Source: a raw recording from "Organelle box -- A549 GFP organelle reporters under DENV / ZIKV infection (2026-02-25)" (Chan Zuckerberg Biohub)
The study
Live A549 human lung adenocarcinoma cells, each well carrying one GFP-tagged organelle marker, were imaged in 3D every 6 h on a spinning-disk confocal, in two uninfected wells, one Dengue-virus well and one Zika-virus well.

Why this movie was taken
It is one of 18 uninfected control fields for this marker (wells A1 and B1), for comparison with 9 Dengue and 9 Zika fields; it was not chosen for any event. Left panel: GFP-tagged EDC4, a P-body marker, as the archive's maximum projection, which may not span the whole cell depth; gamma 0.7, fixed contrast, reduced in size, and the brightest parts can saturate. Right panel: label-free phase of the same field, one plane, reconstructed from brightfield. No nuclear, membrane or infection channel is shown. Scale 0.352 µm per pixel. Only 4 frames, at 0, 6, 12 and 18 h after the first; cells can move, divide or detach unseen between them. No correction for bleaching, drift or focus was added. Fields of one well may overlap and are not independent replicates.

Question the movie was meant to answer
Without virus, how are the EDC4-GFP signal and the cells' number, shape and arrangement distributed over 18 h, and does any of this change?

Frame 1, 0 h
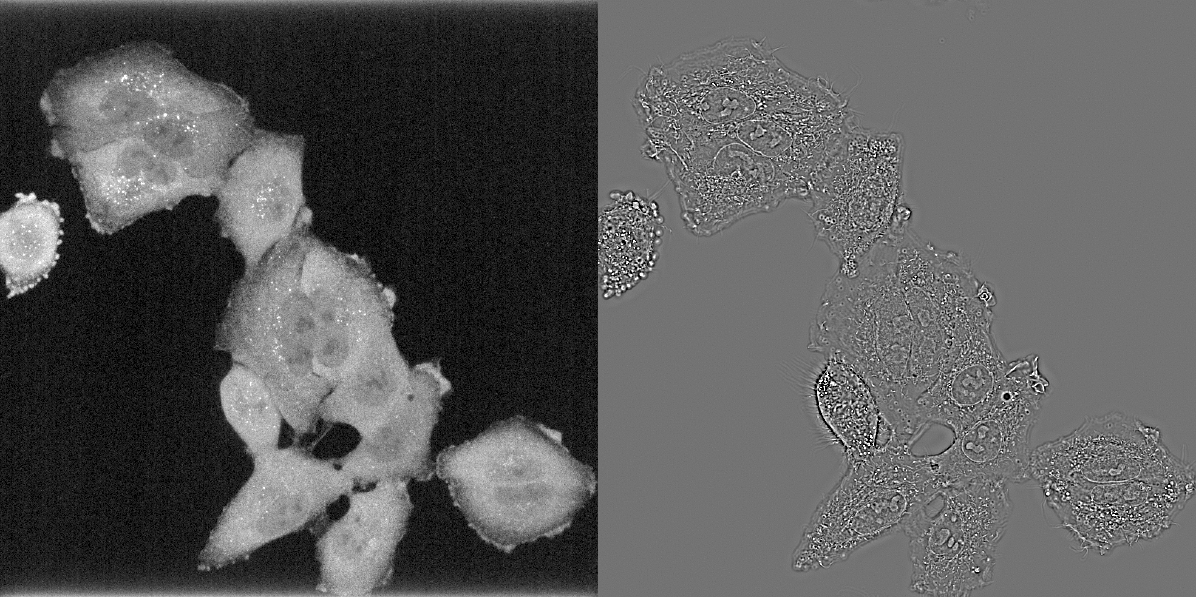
These A549 cells keep EDC4 in two pools: dispersed through the cytoplasm and concentrated in P-bodies. EDC4 is a scaffold that helps bring the decapping enzyme DCP2 together with its activator DCP1 (PMC9987799). From other work, P-bodies are membraneless condensates of decapping factors and untranslated mRNA, most of whose components exchange with the cytosol. They become more numerous through S phase, disperse in mitosis and reform around the end of cytokinesis (PMC3534667), and flaviviruses can reduce them, so these uninfected cells set the baseline for how P-bodies vary as the culture grows.

At the start, about 14 cells form a loose, branching epithelial chain, with nearly two thirds of the substrate bare. Most are flat and spread, with small ruffles or protrusions at free edges, and nucleoli are visible in many nuclei, as expected in interphase. EDC4-GFP is diffuse in the cytoplasm and lower in nuclei. Puncta differ sharply between neighbours: the upper cells, one with a lobed or double nucleus, and their nearest neighbour hold many, mostly clustered beside the nucleus, the central cells have more scattered ones, and several lower cells show few. Cell cycle, translation or reporter level could explain this, but so could the depth captured by the projection. A compact, knobbly cell at the edge looks brighter, probably partly because it is thicker. It still holds many discrete P-bodies, which argues against mitotic rounding and fits a poorly spread or stressed cell better. The isolated pair on the right, with flattened nuclei mirrored across a straight border, may be recent sisters.

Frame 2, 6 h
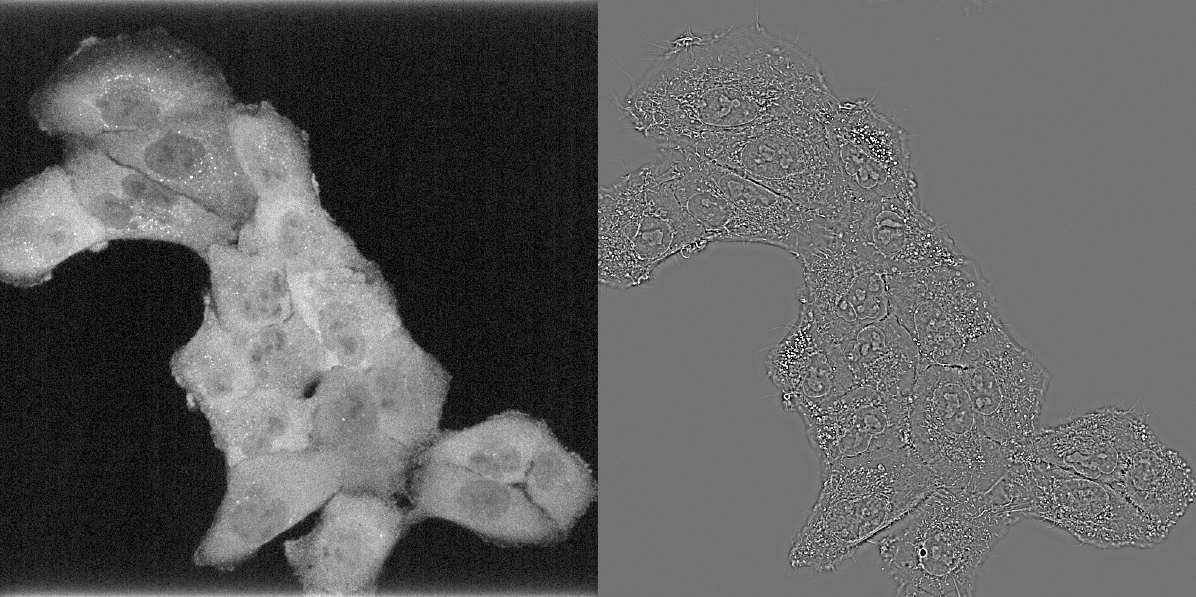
The colony is filling in and probably dividing: about 14 cells have become about 18, with 19 nuclei, and cell-covered area has grown by roughly a fifth. The narrow bridge between the upper and central groups is now a continuous, broader band, with most internal gaps closed. The group on the right, two cells at 0 h, now shows three nuclei with clear cell borders and a narrow contact to the colony; one of the pair may have divided, though entry of a neighbour is possible. No mitosis was caught. A flat cell with a nucleolated nucleus and some P-bodies now occupies the edge where the compact cell sat; if it is the same cell, it has spread and joined the colony. The smooth concave margin beside it suggests contractile tension along a free edge.

The upper cells keep their P-body clusters, including an apparently binucleate cell whose cluster remains beside its nuclei. Many central cells now have fewer, fainter EDC4 puncta, and across the field the density of bright puncta has fallen by roughly half while diffuse signal is unchanged. Bleaching or falling expression alone should also have dimmed the diffuse pool, so a shift out of P-bodies is likelier. Recent division could contribute, since daughters are known to carry fewer P-bodies than their mother (PMC3534667), as could cell replacement or projection depth. Uninfected P-body number therefore varies without virus.

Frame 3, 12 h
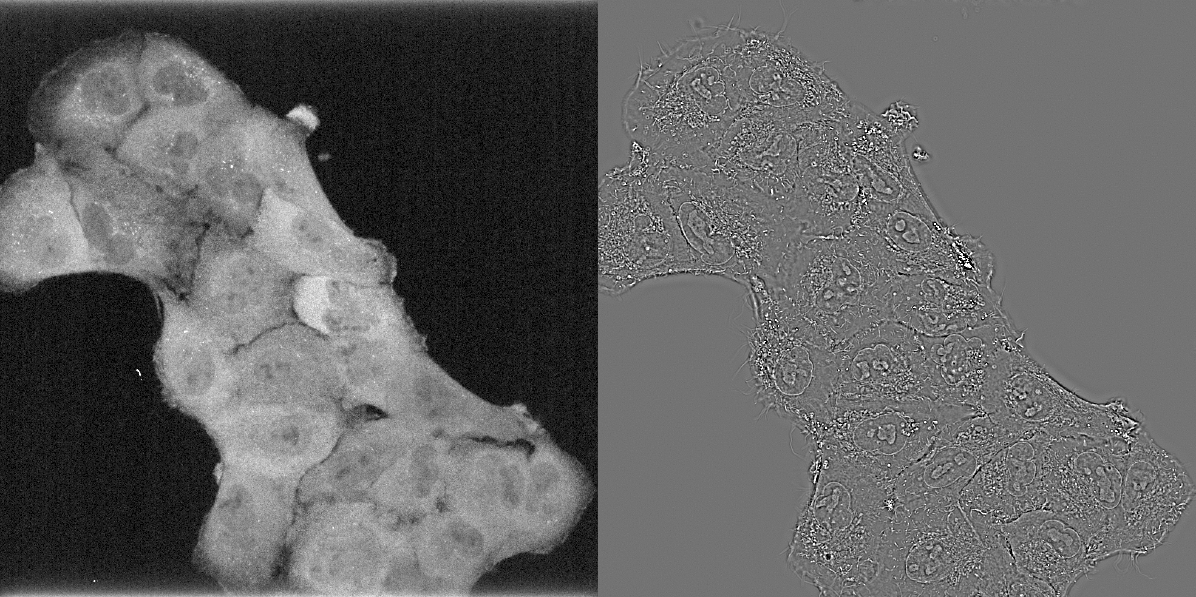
The cells are knitting into a more continuous sheet, probably by spreading, migration and further division. The right-hand group, joined at 6 h by a narrow contact, has merged broadly with the lower colony, leaving slits and a small gap where neighbours have not fully sealed. I count about 23 nuclei, up from 19. Two cells with smaller nuclei now share the top edge where one broad cell with a large nucleus lay, fitting an unseen division, though rearrangement is possible.

The conspicuous P-body clusters of the upper cells are largely gone, leaving sparse, fainter puncta while diffuse EDC4-GFP stays almost as bright as before. A division there would fit, since mitosis disperses P-bodies, but they normally reform as daughters separate, so dispersal alone should be brief; changed mRNA translation, cell turnover or projection depth could contribute. The nearly steady diffuse pool makes bleaching a poor sole explanation. The binucleate cell still sits on the concave margin with its two nuclei touching, and it keeps a weaker P-body cluster beside them; a neighbouring upper cell also retains a few bright puncta. Without virus, then, visible P-bodies can decline within 6 h, though not in every cell.

One central cell has a bright cytoplasmic crescent beside its nucleus, probably a thicker region rather than a giant P-body. A small blebby body at the upper free edge could be a rounded cell or shed fragment.

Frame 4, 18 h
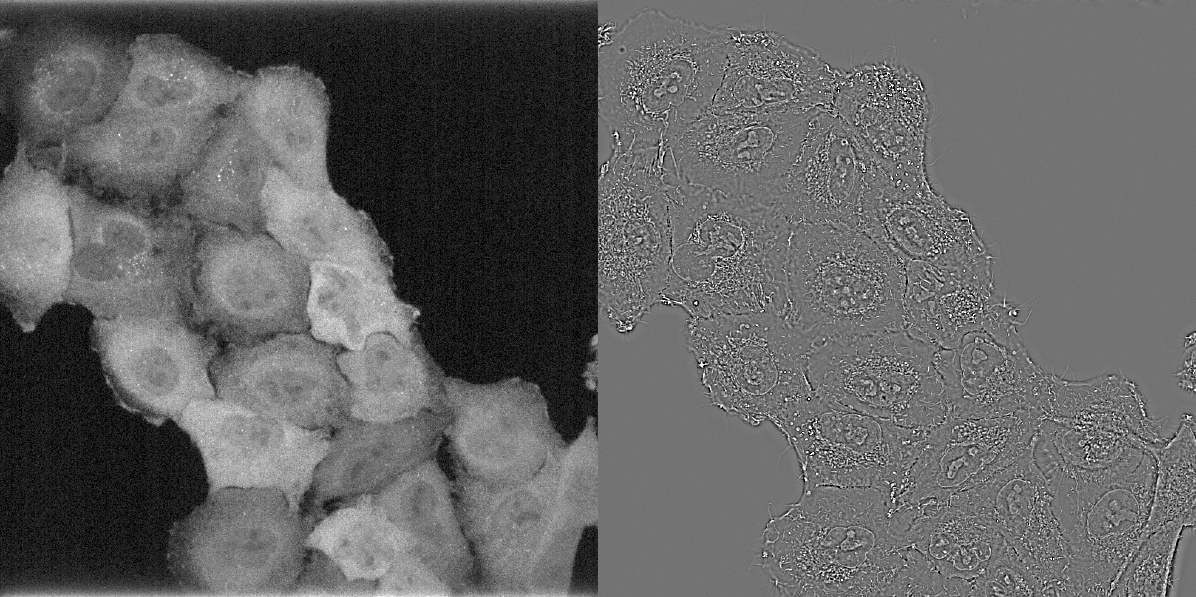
The cells stay joined and the sheet goes on spreading: the area they cover grows by nearly a fifth in this interval, while I count about 24 nuclei, close to 12 h. Most of this growth is therefore spreading and movement rather than added cells, although a thick-edged, elongated cell has entered at the right and traffic across the field edge could mask division or loss. Several central cells look domed and separately outlined, with thicker perinuclear regions, thin margins and dark, thin or open seams between them. Shifting tension and adhesion probably drive this. The long, smooth margin on the left has become a narrow notch, as the cell below it lies roughly 14 µm farther along the gap, if it is the same cell, and the edge cell now has a downward protrusion. The blebby body is no longer visible at the upper edge.

P-bodies remain sparse but persist in particular cells. The binucleate cell beside the notch keeps a cluster next to its paired nuclei, and a nearby upper cell retains several bright puncta. The crescent cell, if the same one, is now compact and bright throughout, favouring thickness over a giant P-body. Diffuse EDC4-GFP is about 15% lower across the cells and differs more sharply between neighbours. Thinner spreading, expression, or bleaching and focus for the overall fall could each contribute.

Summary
EDC4 moves between the cytosol and P-bodies, condensates that from other work hold decapping factors and untranslated mRNA. Visible P-bodies therefore depend on each cell's cycle and translation state, while spreading, division and junctions shape the colony.

At 0 h about 14 cells formed a loose chain. Upper cells held P-body clusters beside their nuclei, central cells had scattered ones, and several lower cells had few; a compact edge cell also held many. By 6 h about 19 nuclei lay in a continuous band. The upper clusters persisted, while many central cells had fewer, fainter puncta. By 12 h, with about 23 nuclei, the right-hand group had merged with the colony and most upper clusters had faded, except a weaker one in a binucleate cell. By 18 h the count had levelled at about 24, but the sheet kept spreading, cells looked more separately outlined, and a few, including the binucleate cell, kept P-bodies. Diffuse EDC4-GFP held nearly steady to 12 h, then fell by about 15% and differed more sharply between neighbours. No mitosis was caught.

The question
The movie answers this largely for one field. Without virus, EDC4-GFP is mostly diffuse in the cytoplasm and lower in nuclei, with P-bodies unevenly shared among cells. The density of bright puncta falls by roughly half from 0 to 6 h, nears the detection limit by 12 h outside particular cells, and stays sparse at 18 h. Nuclei rise from about 14 to 23 by 12 h, then plateau, while covered area grows throughout, from about a third of the field to more than half, so late expansion is mainly spreading. Bleaching alone is unlikely to explain the early loss, because the diffuse signal barely changed; focus, projection depth and cell turnover could still contribute, and cells crossing the field edge affect the counts. The loss is not peculiar to this field: bright-puncta density also fell clearly in two other uninfected fields, one from each control well, and less clearly in a third, where one unusually punctate cell kept its bright puncta. Dengue and Zika fields must therefore be compared with controls at the same time, since fewer P-bodies alone need not mean infection. The cause is not shown: growing crowding, division and time in imaging all change together.

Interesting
1. A cell near the left margin, with a lobed or double nucleus at 0 h and two nuclei from 6 h, appears to keep a P-body cluster beside them in all four frames, weaker at 12 h, while puncta fade in others. Failed cytokinesis may have left it out of the cycle, sparing its P-bodies from the dispersal known in mitosis (PMC3534667). Moderate confidence in the cell's identity, low in the mechanism. Test with frequent imaging, a membrane marker and a FUCCI cycle reporter.

2. Diffuse EDC4-GFP differs sharply across cell borders at 18 h. The difference is clear, its cause uncertain: reporter expression, or some cells being thicker while others spread thin. Test by normalising full z-stacks to a cytosolic volume marker, and by staining endogenous EDC4.

3. The colony keeps a smooth concave edge at 6 and 12 h, which becomes a narrow notch by 18 h as the cell below seems to advance along the gap. A contractile actomyosin cable may span the edge, but crawling by that cell would narrow it too. High confidence in the shape change, low in the mechanism. Test by imaging F-actin and myosin II, with laser cutting or blebbistatin.

